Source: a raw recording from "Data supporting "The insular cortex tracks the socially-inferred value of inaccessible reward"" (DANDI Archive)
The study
Male mice learned that a cue predicts a chocolate milkshake, then got the cue with the reward out of reach while three, one or no other mice could get it. The authors image the anterior insular cortex to ask how it represents a reward only others can reach, and whether exclusion changes responses to pain. Each session was followed by innocuous and painful stimuli.

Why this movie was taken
It is one of many such recordings, not chosen for its content, and may be uneventful. It is an excerpt, 4.4 min into a 21 min touch and pain test after a one-mouse exclusion session. Awake wild-type C57BL/6J male, intermediate social rank; one-photon miniscope through a GRIN lens. GCaMP7f brightens when neurons are active. Left: fluorescence, fixed contrast. Right: dF/F of the same field against each pixel's 25th percentile in this clip (brighter = increase). 200 frames, about 0.3 s apart (3 raw frames averaged), 0 to 59.7 s. Logged, possibly approximate: light touch (0.16 g von Frey filament) 14.8 s; unspecified event 36.6 s; pressure (2.0 g filament) 53.3 s. No scale. Stored motion-corrected and apparently spatially filtered: dF/F is relative and dark halos may be artefacts. No further motion or bleaching correction.

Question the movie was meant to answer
Does activity in the field change around the touch, the other event or the pressure, and if so where and when, compared with activity at other times?

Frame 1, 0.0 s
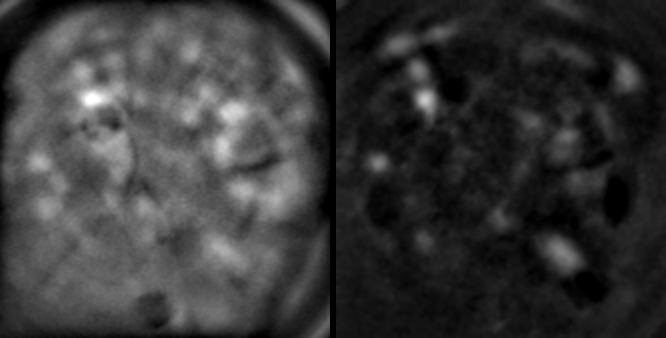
The anterior insular cortex of this awake mouse is already active about 15 s before the first logged touch, but only in a scattered minority of its cells. GCaMP7f is well above its clip baseline in a few soma-sized spots: a close pair near one edge of the field, a lone cell beyond them, one at the opposite margin, and a larger elongated patch that may be two neighbouring neurons. Most of the remaining tissue sits near baseline. Several cells that are bright in raw fluorescence are only weakly raised in dF/F, so their brightness probably reflects indicator level or steady calcium rather than a current burst. Dark curved lines are probably blood vessels absorbing light. Black patches may be filter halos, or cells silent now but active in much of the clip that sets their baseline, so I would not read them as inhibition.

When a neuron fires, calcium enters through voltage-gated channels and GCaMP7f brightens, then fades as calcium is cleared. A rise therefore dates the spiking, whereas brightness alone may be left over from earlier firing. In other work, many anterior insular neurons change activity during social contact (PMC7529241), and the insula is tied to pain, emotion and bodily state (PMC10352765). Here, after exclusion from reward, the test is whether light touch, an unspecified event and firmer pressure recruit cells beyond this spontaneous activity, which could itself reflect movement, arousal or internal state.

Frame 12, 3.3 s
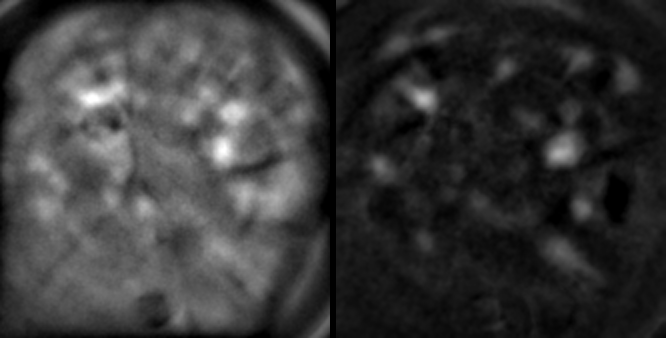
The insular population is handing activity from one small set of cells to another, still more than 11 s before the logged touch, so this turnover belongs to the baseline. The clearest recruit in dF/F is a neuron beside the dark, vessel-like line: GCaMP7f climbs by 1.2 to 1.5 s, holds, then steps up again to its highest level yet at 3.3 s. That is more like two bursts, with calcium accumulating, than one. A smaller neighbour across the line follows a similar two-step course, near 1 s and again at 3.0 to 3.3 s. A larger rise in raw fluorescence occurs in a neuron bordering the dark gap in the cluster near the field edge; it climbs from about 1.2 s but starts so far below its clip baseline that dF/F shows only a black patch filling in.

Meanwhile the elongated patch dims gradually over about 2 s, as calcium is cleared. In the close pair, one member fades while the other stays active, and signal appears on its flank by 2.7 s, probably from a separate neighbouring cell.

The black area beside the elongated patch disappears chiefly because a second cell there fires, brightening between 0.3 and 2.1 s. The mixture of rises and falls argues against a single field-wide arousal signal, though movement or internal state could still drive individual cells.

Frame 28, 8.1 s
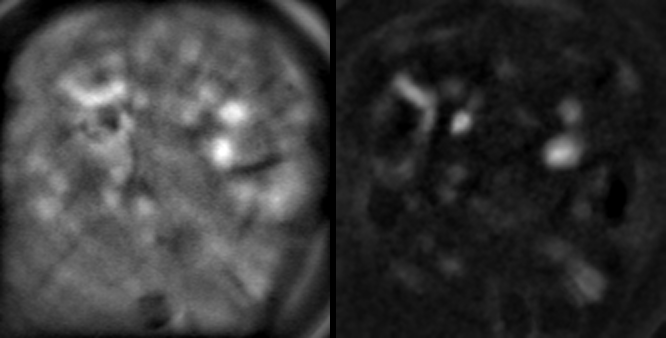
The insular population keeps rotating its active cells while one neuron stays bright, all still more than 6 s before the touch. The neuron beside the dark, vessel-like line takes a third step up in GCaMP7f, peaking near 6.6 to 6.9 s, and then falls slowly. Its steady brightness thus comes from bursts landing on calcium not yet cleared, and need not mean spiking throughout. The cell just above it rises by 4.2 to 4.5 s, then weakens, while the smaller neighbour across the line fades. Late on, a separate soma-sized patch brightens near the margin, from about 6.6 s, beside an elongated patch that had dimmed.

Near the dark gaps, a beaded rod appears by 4.8 s. It is probably two adjacent neurons brightening together, since a round soma stands out at its far end in raw fluorescence; that cell then fades, while the one at the near end fires again from 7.5 s, leaving a compact bright spot by 8.1 s. A nearby band extends into a bent line bordering the dark patch. Its upper arm brightens in quick steps near 5.5 and 7 s, as a firing cell or dendrite would, but the line's full shape is not resolved into somata.

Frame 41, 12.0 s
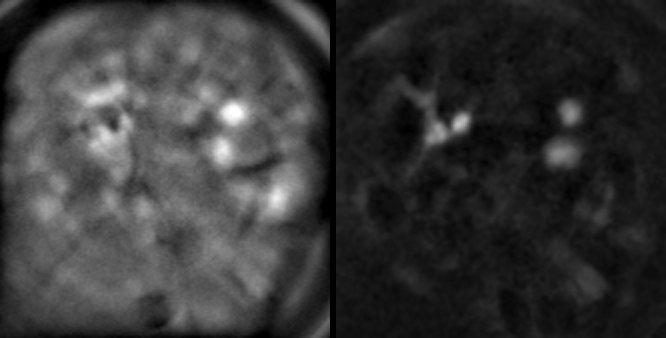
The insular population is shifting its balance among cells already active and adding one strong newcomer, still almost 3 s before the touch. The neuron beside the dark, vessel-like line slowly loses GCaMP7f signal with no new step, so it has probably stopped bursting while calcium clears. Its neighbour just above climbs from about 9.6 to 10.8 s and then holds, suggesting renewed firing. The patch near the margin fades. Beyond the dark line, a black area disappears as the bright cell there gains fluorescence up to about 10 s. That black area marked a cell silent relative to a baseline set over the whole clip, so its disappearance is that neuron becoming active, not the end of a filter halo.

The bent line dims along its upper arm while a soma-sized patch at its lower end brightens strongly from about 9.3 s, in raw fluorescence too, with a thin extension by 12.0 s that may be a dendrite. The compact spot beside it fades until 11.4 s, then rebounds by 12.0 s. Such abrupt rises, each followed by a slow fall, are the course expected of neurons. The dark gap they border stays in place, so its changing outline is better explained by these cells brightening around it than by blood flow or tissue shift.

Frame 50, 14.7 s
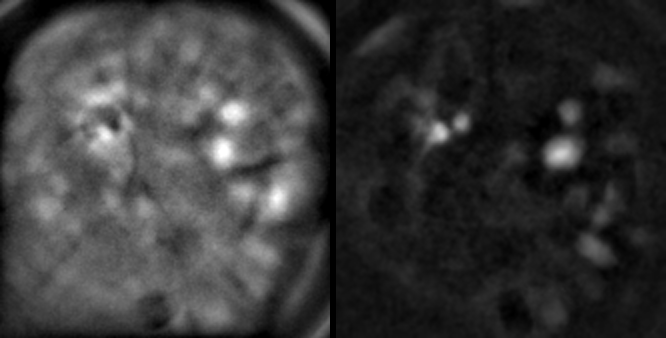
At least five insular neurons, spread across the field, begin rising together just before the logged touch, unlike the earlier one-by-one turnover. The neuron beside the dark, vessel-like line is still easing at 13.2 s, then gains GCaMP7f signal steeply by 13.8 s and nears a plateau by 14.4 s, as expected from a fresh burst on top of calcium not yet cleared. An elongated cell near the margin lights up over the same second beside the patch that is still fading, so these are different neurons. Fainter rises begin by about 13.5 s at a cell on another margin and in a spot beside the cluster, and by 14.1 s in a neuron at the margin beside a dark oval patch. The cell just above the strongest neuron declines, so this is not a uniform brightness change. These rises lead the 14.8 s log entry by about 0.7 to 1.6 s, so they could reflect approach of the filament, movement or spontaneous firing; imprecise logging also leaves contact possible.

Earlier, a weakly active mid-field cell stands out with a thin, straight process, probably its dendrite, at 12.6 to 12.9 s, then fades. The bent line's upper arm and the compact spot dim, while the neuron at the line's lower end stays bright.

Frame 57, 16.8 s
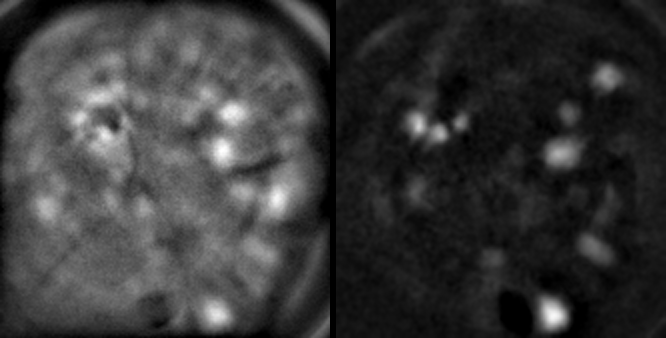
The insular population carries on a recruitment that began before the logged touch and adds a few cells after it. The clearest riser is the neuron at the margin beside a dark oval patch: its GCaMP7f, already slightly raised by 14.1 s, ramps through the touch and steepens near 16.2 s, still rising at 16.8 s, consistent with accelerating firing. A cell at another margin and the third spot joining the cluster around the dark gaps climb steadily over the same period, also from before the touch. New starts are fewer: a soma near the opposite margin rises from about 15.6 s, and an elongated cell along that side from 16.5 s. The neuron beside the dark, vessel-like line slowly dims, so its pre-touch burst is not renewed.

The touch may have prolonged or steepened ramps already under way, but their onsets cannot be assigned to it as logged. The later starts, 0.8 to 1.7 s after the entry, are slower than GCaMP7f needs to report a prompt volley, so delayed processing, orienting, movement or spontaneous turnover fit at least as well. The oval deepens in close step with its neighbour's brightening, as a filter halo would, so I would not read it as inhibition.

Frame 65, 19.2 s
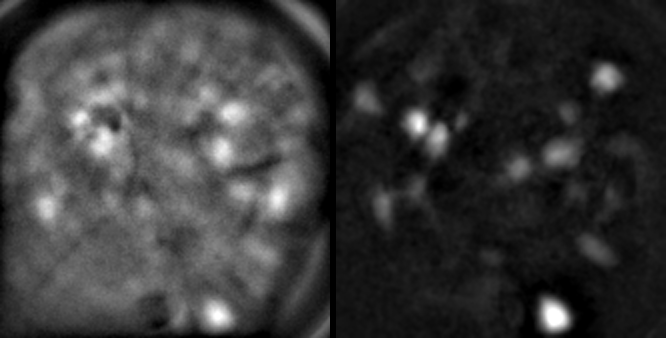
The insular population keeps adding active neurons 2 to 4 s after the logged touch, while cells recruited just before stay bright. GCaMP7f rises in an elongated cell near the margin up to about 18.9 s, and a soma along that same margin, which began earlier, climbs to a plateau by 18.9 s. A mid-field neuron near the long-active one starts at about 17.1 s and becomes clear by 17.7 s. These overlapping rises in cells far apart suggest a shared input, although chance overlap is possible. The neuron beside the dark oval reaches its brightest near 18.6 s and stays at the display limit. Starts this late are too slow for a prompt touch response; movement, arousal or spontaneous turnover fit at least as well.

The oval begins to fill from about 18.9 s, although its neighbour remains bright, because a second neuron there starts to fire: raw fluorescence at that site climbs while the halo should persist. In the cluster, the spot that joined last becomes the brightest and its neighbour strengthens again, while the older compact spot fades, so its members vary independently, as separate neurons would.

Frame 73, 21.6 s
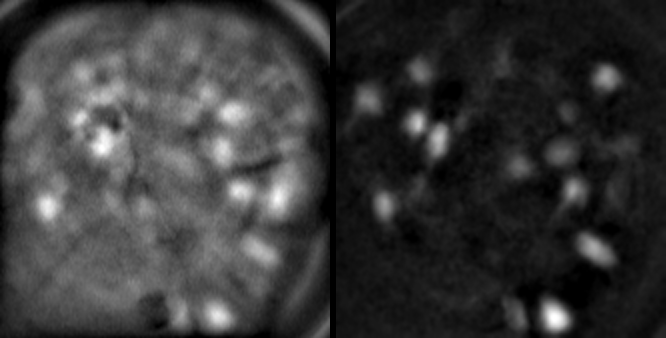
The insular population keeps recruiting cells one after another, now 5 to 7 s after the logged touch. The clearest is a neuron across the dark, vessel-like line from the long-active one: GCaMP7f is faint at 19.2 s, jumps by 20.1 s, then falls only slowly to 21.6 s. That fast rise fits a burst, and the slow fall may simply be calcium clearing. A thin, straight process lights up with the soma, probably a dendrite invaded by the same activity. Next to the brightest marginal neuron, the cell that filled in the dark oval climbs to a plateau by about 20.1 s, so two adjacent neurons are now active there.

The elongated cell near the margin stays weak until 20.7 s, then climbs steeply by 21.3 s, as another soma-sized spot emerges beyond the cluster. Meanwhile the long-active neuron fades, and the brightest marginal neuron eases slightly.

These onsets are spread over about 2 s and come long after contact, so they look more like ongoing turnover, or slow changes in arousal or movement, than a locked touch response.

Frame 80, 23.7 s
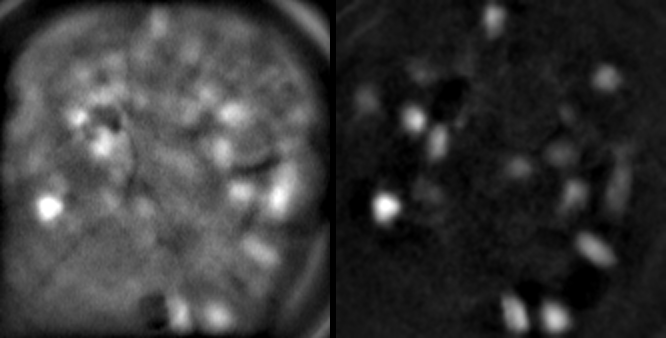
The insular population turns over again, 7 to 9 s after the logged touch, as three cells at widely separated edges of the field ramp up in overlapping fashion. The strongest, across the field from the dark, vessel-like line, was already active; its GCaMP7f climbs anew from about 21.3 s to reach the display limit by 23.7 s. A previously quiet cell at another edge rises from about 22.3 s, and the immediate neighbour of the formerly brightest marginal neuron steps up again from about 22.5 s. Ramps lasting a second or more suggest calcium building up through repeated spikes. Their overlap could reflect shared arousal or movement, or chance, but is too late for a prompt touch response.

The cell beyond the cluster fades, and the formerly brightest neuron eases. Within the cluster, one spot brightens slightly again while its neighbour dims, so these members still vary independently. The dark area beside the marginal pair deepens as the nearer member of that pair brightens, which is how a filter halo behaves.

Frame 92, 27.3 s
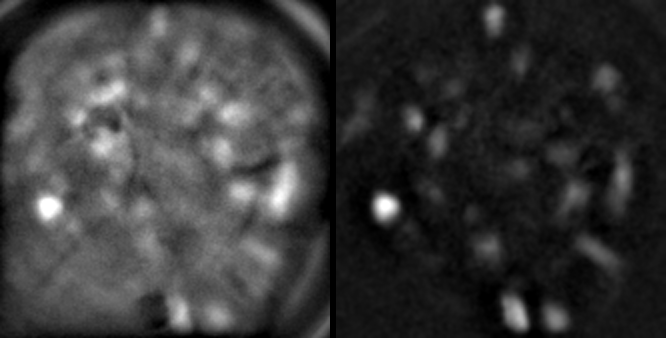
One neuron dominates the insular population as many others fade, 9 to 12.5 s after the logged touch, although new cells keep starting weakly. The dominant neuron, which had ramped to become the brightest, stays at the display limit throughout. Clipping hides whether it is still firing or already losing calcium, so its brightness alone does not show persistent spiking.

Elsewhere the bright signals mostly ebb. The diagonal elongated cell thins and dims, both bright spots in the cluster decline together, and the two adjacent marginal neurons differ, one fading while the other peaks near 24.6 s and holds better, so those neighbours vary separately. The cell at the far edge peaks at about 24.9 s and then falls. A broad, soft patch emerges by 25.5 s and persists, probably a cell out of focus, and a faint cell appears near the opposite margin by 26.7 s. The elongated patch near the vessel-like line strengthens slowly.

The cluster's dark area fills in from about 25.5 s as the neuron bordering it brightens strongly in raw fluorescence. It looked black only because it was silent against its own clip baseline. None of this is tied to a logged event, so it serves as baseline.

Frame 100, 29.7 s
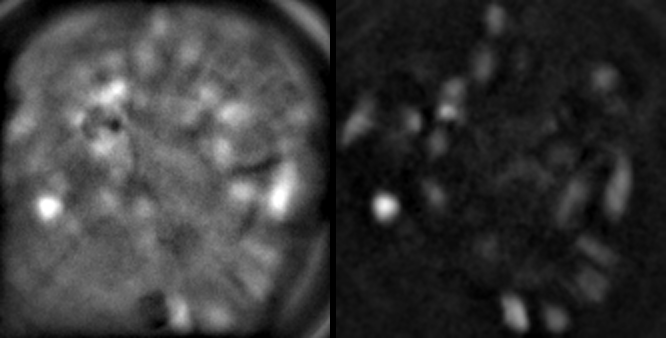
The insular population keeps recruiting cells, 13 to 15 s after the touch and about 7 s before the next logged event. GCaMP7f rises gradually in an elongated cell at the margin to about 29 s, and by 28.2 s in a patch beside the diagonal elongated cell, which then holds. A cell beyond the cluster is faint at 28.8 s and clear by 29.4 s. Meanwhile the broad, soft patch fades and the dominant neuron eases only slightly in dF/F, as slow calcium clearance would allow with or without further spikes. Overlapping but staggered onsets suggest loosely shared drive, perhaps arousal or movement, or ordinary turnover. With no logged stimulus, this shows that several cells can be recruited within about 2 s without one.

In the cluster, the soma-sized spot that had filled the dark area continues to brighten first, then a compact one beside it climbs from about 27.3 s until 29.7 s, as the two older spots weaken. Both rise in raw fluorescence around a dark gap that stays in place, so they are probably two neurons at its rim.

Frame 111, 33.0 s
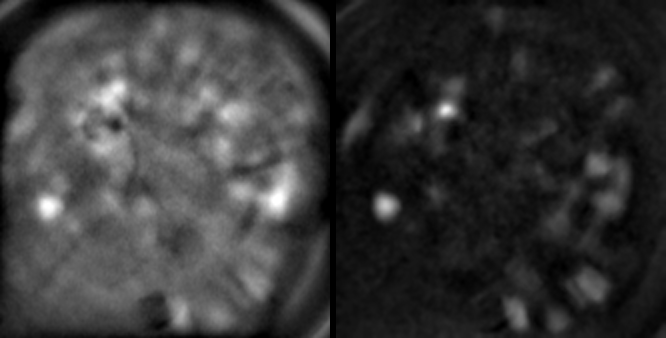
The insular population shifts its activity toward the side of the dark, vessel-like line, still over 3 s before the next logged event. The elongated patch at the line's end loses its uniform shape: its upper part weakens while a soma-sized spot stands out at its lower end by 31.2 s, supporting my first guess of two neighbouring neurons. A thin extension from that spot is visible by 31.8 s, perhaps a dendrite. The patch beside the diagonal elongated cell then brightens at 32.4 to 33.0 s, as that cell fades, and another spot appears over the line itself from about 31.8 s. In raw fluorescence that last spot grows as a small soma at the line's edge while the line beside it stays in place, so it is probably a neuron starting to fire, though the dark background there inflates its dF/F.

Elsewhere, cells beyond the cluster fade, the dominant neuron eases slowly, and the cluster's compact spot rebrightens by 33.0 s. Such divergent changes argue against a field-wide signal; with no logged stimulus, they extend the baseline turnover.

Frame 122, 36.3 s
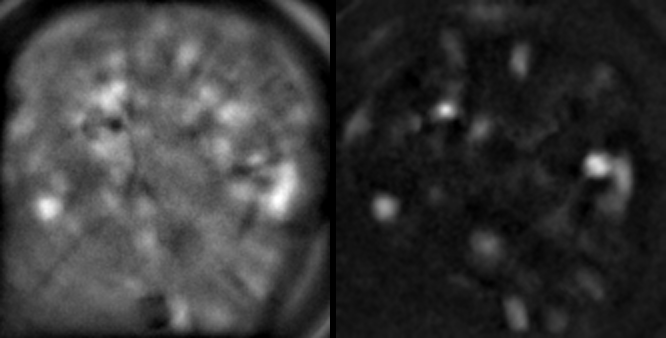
The insular population recruits neurons in two waves, both starting before the 36.6 s event. First, a neuron near the field edge beyond the cluster climbs steeply in GCaMP7f by 33.6 s, peaks near 34.2 to 34.5 s, then dims, as expected from a burst followed by calcium clearance. A broad, soft patch, probably an out-of-focus cell, appears abruptly at 34.2 s, peaks around 35 s and eases. Meanwhile the patch beside the diagonal elongated cell fades and the dominant neuron keeps easing.

The second set starts within about 1.5 s of the log entry. The spot overlying the vessel-like line steps up again from about 35.4 s, a small elongated cell near the opposite margin begins to rise at about the same time, and a soma-sized spot beside the cluster follows by 36.0 s. At the line's end, the elongated patch's upper part recovers from about 34.5 s and its lower spot blends in. Their opposite changes still favour two neurons. The dark line seems to break up in raw fluorescence because the soma on its edge brightens; the line's ends do not move.

Appearing just before the log entry, this wave could be spontaneous, movement-related or an event logged slightly late.

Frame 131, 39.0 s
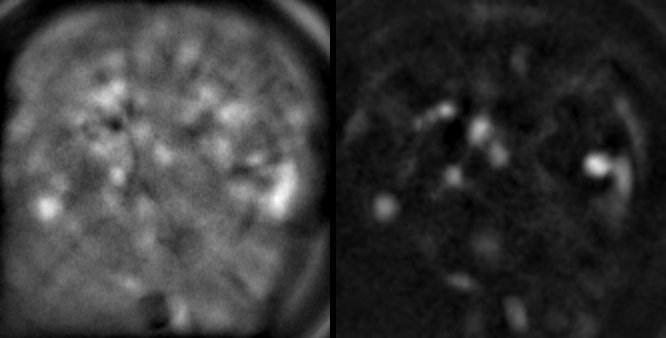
The insular population builds activity in a small group beside the cluster, from just before to 2.4 s after the unspecified event. The soma-sized spot already rising at 36.0 s peaks near 36.6 to 36.9 s, then dims until about 38.1 s, when a diffuse glow lies beside it. A neuron just below it starts rising by 37.2 s and is clear by 38.1 s, the upper one fires again from 38.7 s, and by 39.0 s both are distinct and bright. A third soma-sized spot nearby begins at about 37.2 s and strengthens quickly. These spots also emerge in raw fluorescence, supporting real calcium rises. Far off, near the opposite margin, the small elongated cell that began about a second before the event is clear by 37.2 s and holds.

Meanwhile the broad, soft patch and a distant elongated cell fade, so there is no field-wide increase. The two neurons that start about half a second after the log entry have the timing a response would need, but the first soma, the elongated cell and the spot over the vessel-like line all led it, so one shared surge that began before the entry is as likely.

A beaded band beside the compact spot and a thin arc along the lens margin also brighten; their origin is unresolved, and I would not count them as neurons.

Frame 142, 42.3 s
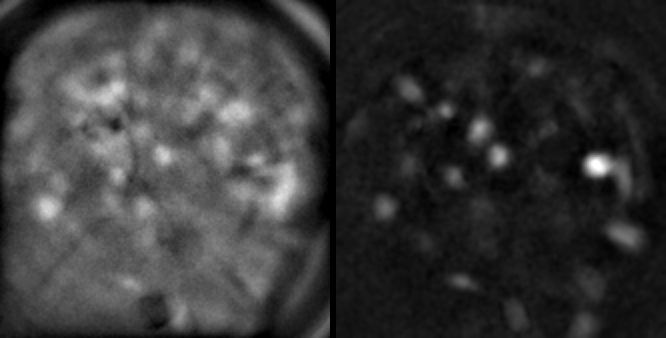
The insular population passes activity between neighbouring cells and then recruits many far apart, 2.4 to 5.7 s after the unspecified event. In the adjacent pair beside the cluster, the upper neuron peaks at 39.6 s and fades. The lower one strengthens to a peak near 40.5 s, stays high to about 41 s, then eases; raw fluorescence brightens at the same soma, so these are probably two cells with separate bursts.

Between about 40.8 and 42.3 s, GCaMP7f starts rising at seven or more sites. Two elongated patches on opposite sides of the field, one beyond the cluster and one at the margin below the vessel-like line, become clear by 42.3 s. The bright cell above the formerly long-active neuron, a neuron bordering the dark gap and the upper member of the pair also turn upward. Such near-coincidence suggests shared input, possibly arousal or movement, but is too late for a prompt event response.

The spot overlying the line steps up to the display limit by 41.7 s while the adjoining elongated patch weakens. Its compact shape, abrupt step and matching rise in raw fluorescence fit a soma firing anew. The beaded band shrinks back to its compact spot.

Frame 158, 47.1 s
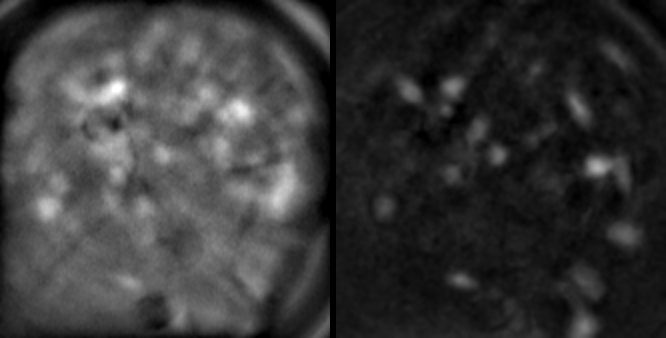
The insular population rotates through brief, separate bursts, 6 to 10.5 s after the unspecified event and over 6 s before the pressure, so this again serves as baseline. In the pair beside the cluster, the upper neuron completes a third burst: GCaMP7f peaks near 42.9 s and then decays, while the lower one only eases. A neuron adjoining the compact spot climbs strongly to a peak near 44.4 s and then falls slowly, with its raw fluorescence following the same course. The elongated patch just beyond it fades nearly to baseline by 46.2 s and brightens again by 47.1 s, which suggests two separate bursts.

Farther off, a cell lights up with a thin process, probably a dendrite, by 44.4 s and soon fades. The spot overlying the vessel-like line eases slowly from saturation, with no new step. A diagonal elongated cell rises from about 46.0 to 47.1 s, and the raw signal there brightens as well. A streak near the lens margin also appears by 44.7 s, but tissue shift could explain it. These staggered, opposing changes argue against one shared drive.

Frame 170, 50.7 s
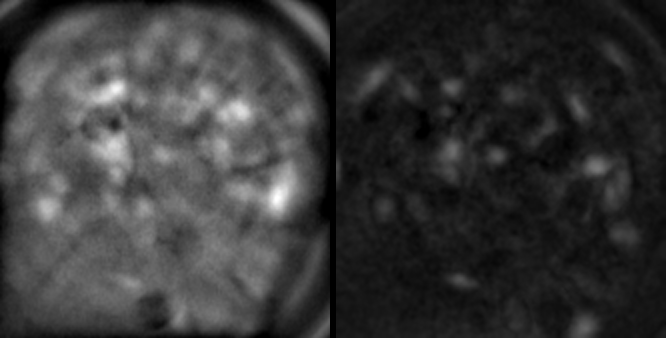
The insular population quiets again before the pressure, still 2.6 s away at 50.7 s, as many cells fade together and few start. GCaMP7f falls gradually in the spot overlying the vessel-like line, the diagonal elongated cell and several distant cells. Falls this slow follow the bursts in this tissue generally, so the quieting probably means few new bursts while calcium clears, rather than firing that tapers in step.

Against this trend, a broad glow beside the dark gaps grows from about 47.4 s and sharpens into a soma-sized focus by 50.1 to 50.7 s. Raw fluorescence brightens there too, so a neuron firing amid out-of-focus or neuropil signal is plausible. At the vessel-like line, the elongated patch's lower part strengthens up to about 50.4 s, clearly in the raw signal, while its upper part weakens, again favouring two neurons. A mid-field neuron also begins a slow climb near 49.8 s and is faintly visible by 50.7 s, well ahead of the pressure. A streak near the margin builds from 48.3 s, but its shape leaves tissue shift possible. The pressure will therefore arrive on an uneven baseline, with some cells declining and others already rising.

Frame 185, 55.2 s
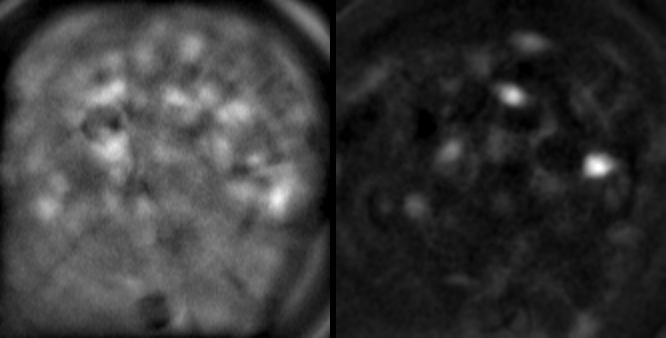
A few insular neurons become strongly active around the logged pressure, but not all of them start after it. A mid-field neuron leads clearly: its GCaMP7f has been climbing since about 3.5 s before the 53.3 s entry, reaches about two-thirds of its full rise by then, and peaks near 54.9 s, so pressure could at most have prolonged a ramp already under way. Two cells toward the nearby margin start rising at 52.8 to 53.1 s, practically at the log entry; one peaks at 53.4 s and fades, like a brief burst, while the other strengthens to 54.6 s and holds.

The best-timed change is at the spot overlying the vessel-like line, which eases until 53.1 s, turns upward within a few tenths of a second of the log entry, and rises steeply to near the display limit at 55.2 s. A round soma emerges there in raw fluorescence while the line's ends stay in place, so renewed firing is much likelier than tissue shift from a flinch.

Most of the field stays quiet. With one trial, and similar bursts seen without stimuli, a pressure response is plausible but not separable from movement, arousal or turnover.

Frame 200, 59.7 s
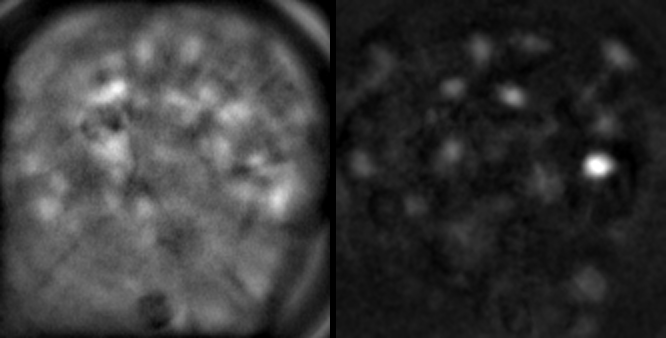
The insular population keeps one neuron strongly active after the pressure and then recruits a scattered set of cells 5 to 6 s later. At the spot overlying the vessel-like line, GCaMP7f dips slightly by 56.7 s, climbs to the display limit by 57.6 to 58.2 s in what looks like a second burst, and stays there; clipping and slow calcium clearance leave open whether it still fires. The mid-field neuron that led the pressure slowly eases. A cell near the margin appears by 57.3 s, peaks near 58 s and fades, in the raw signal too, like a short burst.

A cell at another margin emerges at 58.8 s, and by 59.7 s several more are visible far apart, two of them clearly brighter in raw fluorescence. This near-coincidence suggests shared drive, perhaps arousal or movement, but is too late for a prompt pressure response.

Across the clip, no logged event evokes a consistent, field-wide response; the neuron at the vessel-like line is the best pressure candidate, but it also fired earlier, from about 31.8 to 42 s, with several of its steps unrelated to any logged stimulus.

